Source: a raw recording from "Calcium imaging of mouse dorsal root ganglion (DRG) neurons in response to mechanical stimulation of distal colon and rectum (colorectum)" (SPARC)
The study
The authors image mouse dorsal root ganglia (DRGs, T12 to S1) kept ex vivo in 32–34°C Krebs solution and still connected to the colorectum. They apply distension, mucosal shear and chemicals to the colorectum to find which DRG neurons respond and where they lie.

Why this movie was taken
It is one of many recordings made to survey colorectal sensory neurons, and was not selected for its content. It shows the L1 DRG of a male mouse (14.8 weeks, saline group); the file name indicates mucosal shear (fluid flow along the colorectal lining). VGLUT2 sensory neurons express GCaMP6f (brighter when calcium rises); widefield. Only a small share of a ganglion's neurons serve the colon. Top: fluorescence, reduced in size. Bottom: same field, aligned, rise over baseline relative to surroundings (black none, white 4%), lightly smoothed; it hides field-wide changes, and focus shifts, movement, debris or dust can light it up. 175 frames, 0–34.8 s, one kept in 12, so brief events may be missed. Stimulus onset and scale are not recorded; the record's frame rate and pixel size don't fit this file.

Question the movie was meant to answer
Do any neurons in this ganglion change calcium during colorectal mucosal shear, and if so, which and when?

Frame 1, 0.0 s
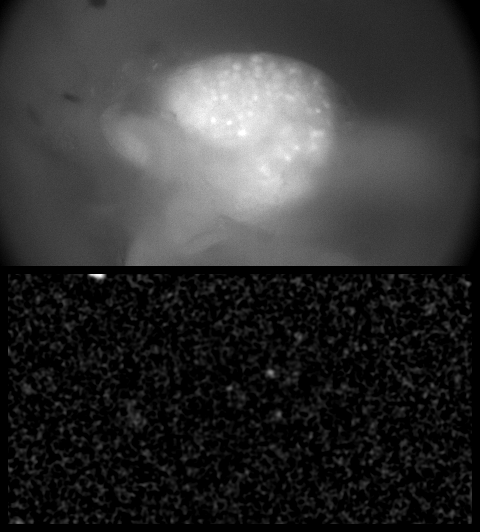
The L1 dorsal root ganglion holds the cell bodies of sensory neurons whose axons run out to peripheral targets and centrally into the spinal cord. A small share of them innervate the colorectum. When flow shears the mucosa, mechanosensitive endings there should depolarise and fire. Spikes that invade the soma open voltage-gated calcium channels, and GCaMP6f in the VGLUT2 neurons brightens, typically rising fast and decaying over a second or more as calcium is cleared. The experiment asks which somata report such traffic. Because stimulus onset is not recorded, timing alone cannot tie a response to shear.

At present the ganglion looks largely quiet. Many round somata stand out against a diffuse glow from deeper, out-of-focus cells and neurites, but their brightness reflects resting calcium, GCaMP level and depth as much as activity. Against baseline, only a few soma-sized points inside the ganglion are slightly raised, the clearest near its centre. These may be neurons with modest ongoing activity or the tail of an earlier transient, but one frame cannot separate that from noise or a small focus difference. The strongest signal lies outside the ganglion at a dark speck of debris, so it is not neuronal.

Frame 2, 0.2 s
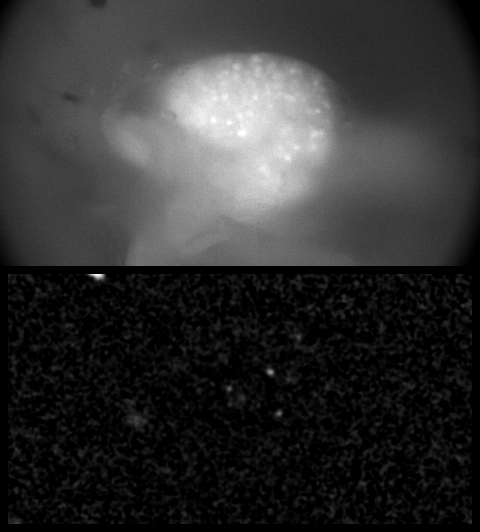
The same few neurons stay slightly above baseline, and no new cell joins them, so the ganglion shows no fresh calcium response over this fifth of a second. Two soma-sized points, one near the ganglion's centre and one a little deeper toward its lower half, hold their positions and roughly their brightness, while weaker ones persist nearby. Because they outlast the background grain, which has faded, random noise is now a poor explanation for the clearest two.

A steady level over 0.2 s fits somatic calcium that is being cleared slowly after earlier spikes, or held up by low-rate firing. A small difference in focus from the baseline period could also produce it, and only a later fall or rise would separate these. The faint, broad patch over the tissue lobe beside the ganglion is too diffuse for a single soma, and probably reflects slight movement or focus there. Nothing yet points to a shear-evoked volley.

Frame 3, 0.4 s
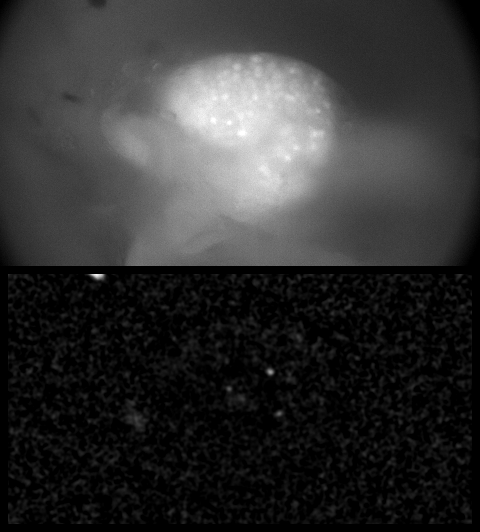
The ganglion remains quiet: no neuron begins a calcium rise over this fifth of a second. The neuron near the centre holds its small elevation, while the one deeper in the lower half is at most slightly dimmer, a difference no larger than frame-to-frame flicker. A fainter soma-sized point in the upper part has sunk towards the grain, so it was probably never a secure response.

The central cell has now stayed level for about 0.4 s. This weakens the idea of a quickly decaying GCaMP6f transient, though it doesn't exclude slow clearance from a large DRG soma. Sustained low-rate firing, or a fixed focus offset from baseline, would fit as well. If shear flow is already on, it is not recruiting any additional visible cells in this ganglion; if it is not, these points are simply the pre-stimulus state.

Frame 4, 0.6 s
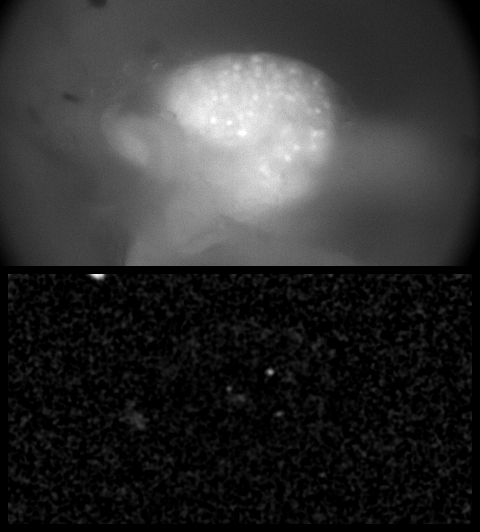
The ganglion stays quiet, with no neuron starting a calcium rise. The central neuron remains as elevated as before, now for about 0.6 s, so whatever holds it above baseline is either steady or clearing too slowly to see on this scale. The neuron in the lower half looks slightly dimmer again. If that continues, it would fit the tail of an earlier transient as pumps and buffers remove calcium, but the step is still within flicker.

The two fainter points left of centre also persist, and they coincide with somata that are among the brightest at rest. There, a tiny shift or focus change could produce a small apparent rise, so they are weak candidates. The central cell does not stand out at rest, which makes that explanation somewhat less likely for it, though not excluded. No shear-evoked recruitment is visible.

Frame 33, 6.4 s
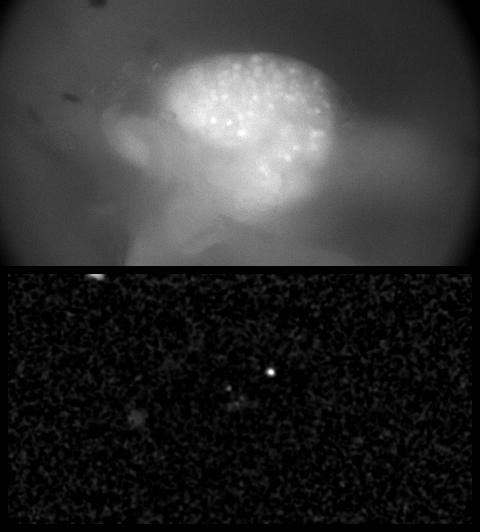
The central neuron has raised its calcium since 0.6 s, and it did so in stages. Its GCaMP6f signal crept from about 1.7% to 2% above baseline by 1 s, paused, climbed to about 3% by 2.6 s, and then had its centre at the 4% display ceiling from about 2.8 s; it is only beginning to ease by 6.4 s. The soma now shows in the fluorescence view while its neighbours stay flat, so a focus offset is a poor explanation. In colorectal DRG neurons, transients from single spikes fall back within 1–2 s and sum once firing exceeds about 0.5 Hz (PMC6513768), so a climb and plateau of several seconds probably means repeated spikes admitting calcium faster than pumps and buffers clear it.

The neuron in the lower half lost its small elevation by about 3 s, which fits clearance after an earlier transient. Of the two weak points left of centre, one is unchanged; the diffuse one strengthened slightly, to about 1%, between 1.5 and 3 s, and could be a deeper, out-of-focus soma or a small displacement beside a bright cell.

The central cell is now clearly active, but spontaneous firing would look the same without a known stimulus onset.

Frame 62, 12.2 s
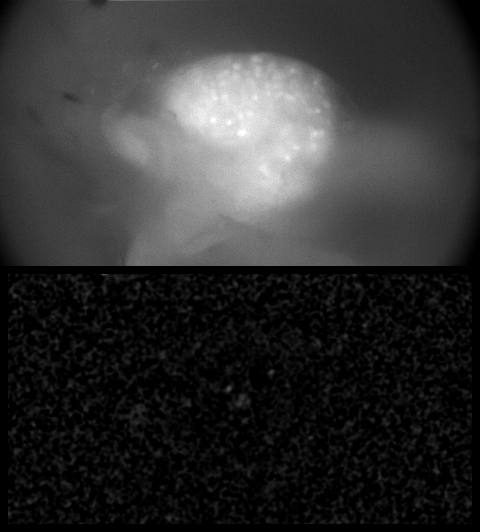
The central neuron has cleared most of its calcium load, but not in one smooth fall. Its GCaMP6f signal drops to about 2% by 8 s, pauses there for almost a second, and reaches about 0.8% by 10.2 s. It then climbs again to about 1.5% at 10.8 s, within roughly half a second, before falling to about 0.6% at 12.2 s. Other somata show neither the fall nor the rebound and stay as sharp as before, so defocus is unlikely. Probably its firing slowed, letting membrane and ER pumps, with mitochondria, outpace entry, and a short burst of spikes briefly reversed this.

The whole ganglion also begins to move. Small, rhythmic displacements, a few percent of a soma's width, appear from about 9 s and are continuous by about 11.5 s. Pulsed flow in the attached colorectum could shake the tissue this way, though pump or bath vibration would too. If they mark the flow, the central cell's main rise came before it.

The weak signals left of centre persist without a matching decay; one remains a diffuse patch beside a bright resting soma. No other neuron is clearly recruited.

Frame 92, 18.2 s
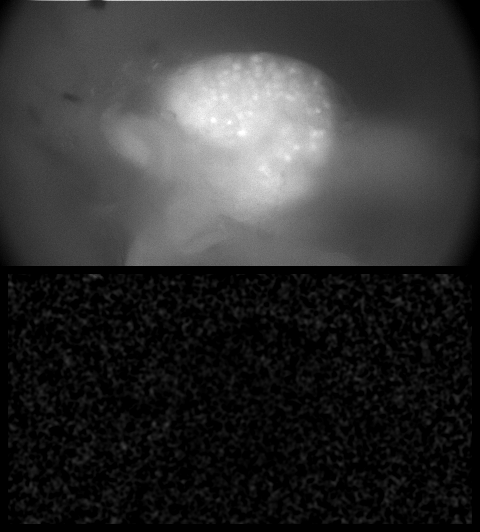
The ganglion has returned to near quiet, and the central neuron has lost the faint calcium residue it still carried at 12.2 s. The residue sank to about 0.4% by 13 s, rose slightly to about 0.8% near 14.6 s and 15.3 s, and is now indistinguishable from the grain. Extrusion and uptake into stores have probably brought calcium back to rest, perhaps interrupted by a few late spikes, but these last brightenings are small enough that movement could contribute.

The tissue keeps up its rhythmic shaking throughout, so whatever drives it is steady. If this is the shear flow, the flow has so far recruited no further visible soma, and the central cell went quiet during it.

The two weak signals left of centre have also faded, along with most of the diffuse patch over the neighbouring lobe. Their shared loss, with the resting somata still sharp, fits a small shift in alignment or focus, or slow bleaching, better than several neurons ending activity together. The same drift might account for part of the central cell's final residue, but not its large isolated rise.

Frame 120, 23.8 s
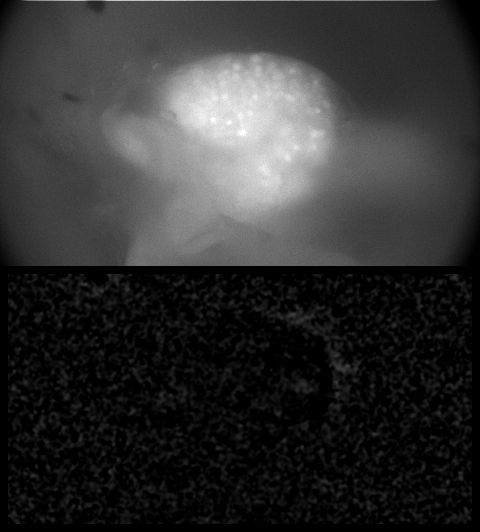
A second neuron has fired: the cell in the lower half, weakly raised at the start, produces a discrete calcium transient. Its GCaMP6f signal leaves baseline at about 19.4 s, peaks near 1.7% at 20.2 s, falls to half by about 21.4 s and is faint by 23 s. The rise in under a second, the slower decay and the confinement to one soma are what a short burst of spikes followed by pump-driven clearance would give. It also makes the cell's early elevation more believable as real calcium. The transient comes while the rhythmic shaking of the tissue continues, so if that marks flow, this cell is a better shear candidate than the central one, which stays at baseline.

At the same time a soft disturbance sweeps across the field, from the neighbouring lobe at about 19 s, along the ganglion's outer margin, to its far side by 23.8 s. Bright tissue beneath it dims by about 1% or less and loses sharpness, while the dark rim beside it brightens. The tissue does not shift locally by a matching amount, so this is probably something translucent drifting through the light path, not calcium and not the ganglion being pulled. It could mask weak responses in cells it covers, but it was not over the lower neuron when that cell lit up.

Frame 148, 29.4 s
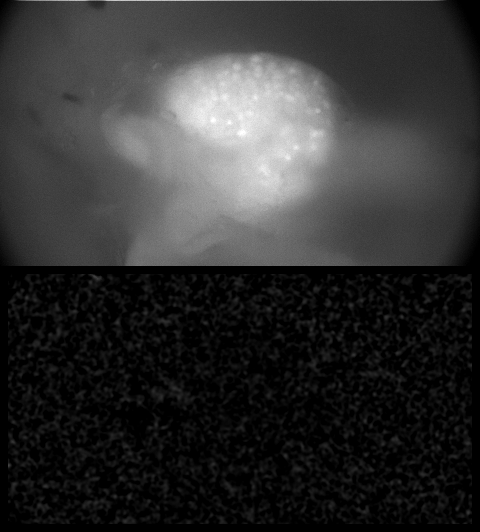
The ganglion settles, and no new neuron raises its calcium between 23.8 and 29.4 s. The lower-half neuron finishes clearing, with a faint trace of about 0.2–0.4% sinking into the grain by about 26 s, a slow tail such as remains while pumps and mitochondria remove the last of a load. The central neuron stays at baseline.

The blurred front leaves the ganglion's far side by about 25 s, and the resting somata it crossed regain their sharpness. No soma under its path is left elevated, so it hid no lasting response, although a small brief one could have passed unseen.

The rhythmic shaking of the tissue continues until 27.4 s and then stops abruptly, within about 0.2 s. An abrupt end fits an external drive being switched off better than a colorectal contraction relaxing, so it probably marks the end of flow or pumping, but the recording carries no stimulus marker to confirm it. Nothing brightens at the stop, so there is no visible off-response. A faint haze where the neighbouring lobe meets the ganglion is too diffuse for a soma.

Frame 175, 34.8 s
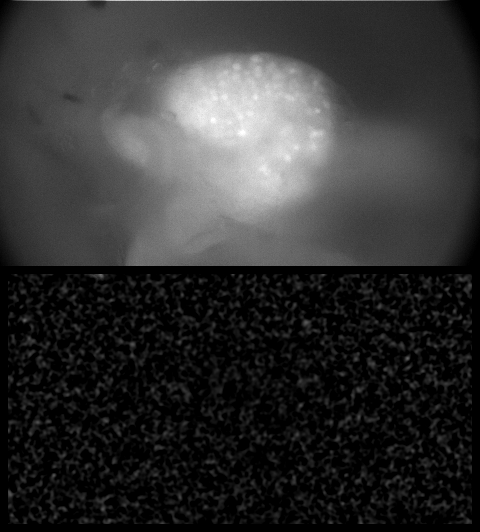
No neuron raises its calcium in these last seconds, but one appears to lose it. A soma left of centre, among the brightest at rest and one of the two weak points of the early frames, dims steadily from about 30 s to the end. By 34.8 s it has lost more than half of its brightness above the surrounding tissue, about 4% of the local signal, while equally bright somata next to it hold steady. Defocus, drift or bleaching would hardly select one cell. More likely this neuron had been holding raised calcium through tonic firing or a sustained load, and it is now clearing it. The rise map shows only increases, so it stays dark there. The fall begins two to three seconds after the shaking stopped, but this order alone does not link them.

The central and lower-half neurons stay at baseline. Grain strengthens in the last frame equally over tissue and empty bath, so it is noise; a slightly brighter point near the ganglion's upper margin appears only then and can't be counted.

The movie therefore identifies a few active neurons, which is compatible with few L1 cells serving the colon. Without stimulus timing or repeats, none is a proven shear detector.

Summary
Colorectal afferents carry mechanical signals from the gut wall past somata in the DRG. Spikes that invade a soma open voltage-gated calcium channels, and GCaMP6f reports the resulting load until pumps, ER and mitochondria remove it. Over this recording almost all of the L1 ganglion was silent, but three neurons changed.

The central neuron was already raised at 0 s. Its calcium climbed in stages to a plateau at about 3–6 s, fell to about 0.8% by 10.2 s, rebounded briefly at 10.8 s, and reached baseline by about 18 s. Sustained firing probably held the plateau, and clearance then overtook entry.

The lower-half neuron was weakly raised at the start and faded by about 3 s. It then produced a clear transient, starting at 19.4 s, peaking at 20.2 s and mostly gone by 23 s. A third soma, left of centre and bright at rest, dimmed steadily from about 30 s to the end, probably losing a tonic calcium load.

The tissue shook slightly and rhythmically, building from about 9 s, continuous from about 11.5 s, and stopping abruptly at 27.4 s. Separately, a blurred front crossed the ganglion at about 19–25 s; it was probably drifting material, not calcium.

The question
The movie answers this partly. Two neurons raise their calcium: the central one (large, 0 to about 15 s) and the lower-half one (at the start, and again at 19.4–23 s). A third lowers its calcium after about 30 s. The other faint signals fit movement or focus offsets.

The movie does not show that shear caused any of this. Stimulus onset is not recorded. The rhythmic shaking may be the flow: another shear recording in the dataset has a similar bout, and the distension recording of this ganglion moves in steps instead. If so, the lower-half neuron's second transient falls within the flow and the central neuron's main rise precedes it. Vibration unrelated to flow remains possible, as does spontaneous firing.

In that distension recording the same three somata are among the few that brighten, which makes it more likely that they serve the colorectum. Brief transients may have been missed. The movement steps there last about 5 s, like the lab's published 5-s pressure steps (PMC6513768), so the clock may be roughly right.

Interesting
1. The lower-half neuron fires a short burst about 8 s after the shaking becomes continuous, then clears. Mucosal afferents are usually silent at rest and answer stroking with a brief burst, but ignore distension (PMC6288476). This cell also brightened weakly during distension, so a muscular-mucosal afferent would fit better, if both responses are real. I am confident of the transient, but not of its cause. Repeated, timed shear steps would test it.

2. The central neuron's calcium climbs in stages, holds a plateau, and rebounds at 10.8 s. Since single-spike signals in these somata fade within 1–2 s and sum above about 0.5 Hz (PMC6513768), the shape suggests repeated bursts. It could be ongoing firing left from the earlier distension test, or spontaneous. I am confident of the shape and the rebound; smaller brightenings at 14–15.5 s are doubtful. Recording spikes from its axon would settle it.

3. One bright neuron loses calcium two to three seconds after the shaking stops. It may have been firing tonically and then fallen silent, or be slowly clearing an old load. I am confident that it dims alone, but its link to the stimulus is a guess, and its brightness was clipped earlier, hiding any changes. Imaging at lower gain through several flow on–off cycles, with retrograde tracing from the colorectum, would show whether it follows the flow.

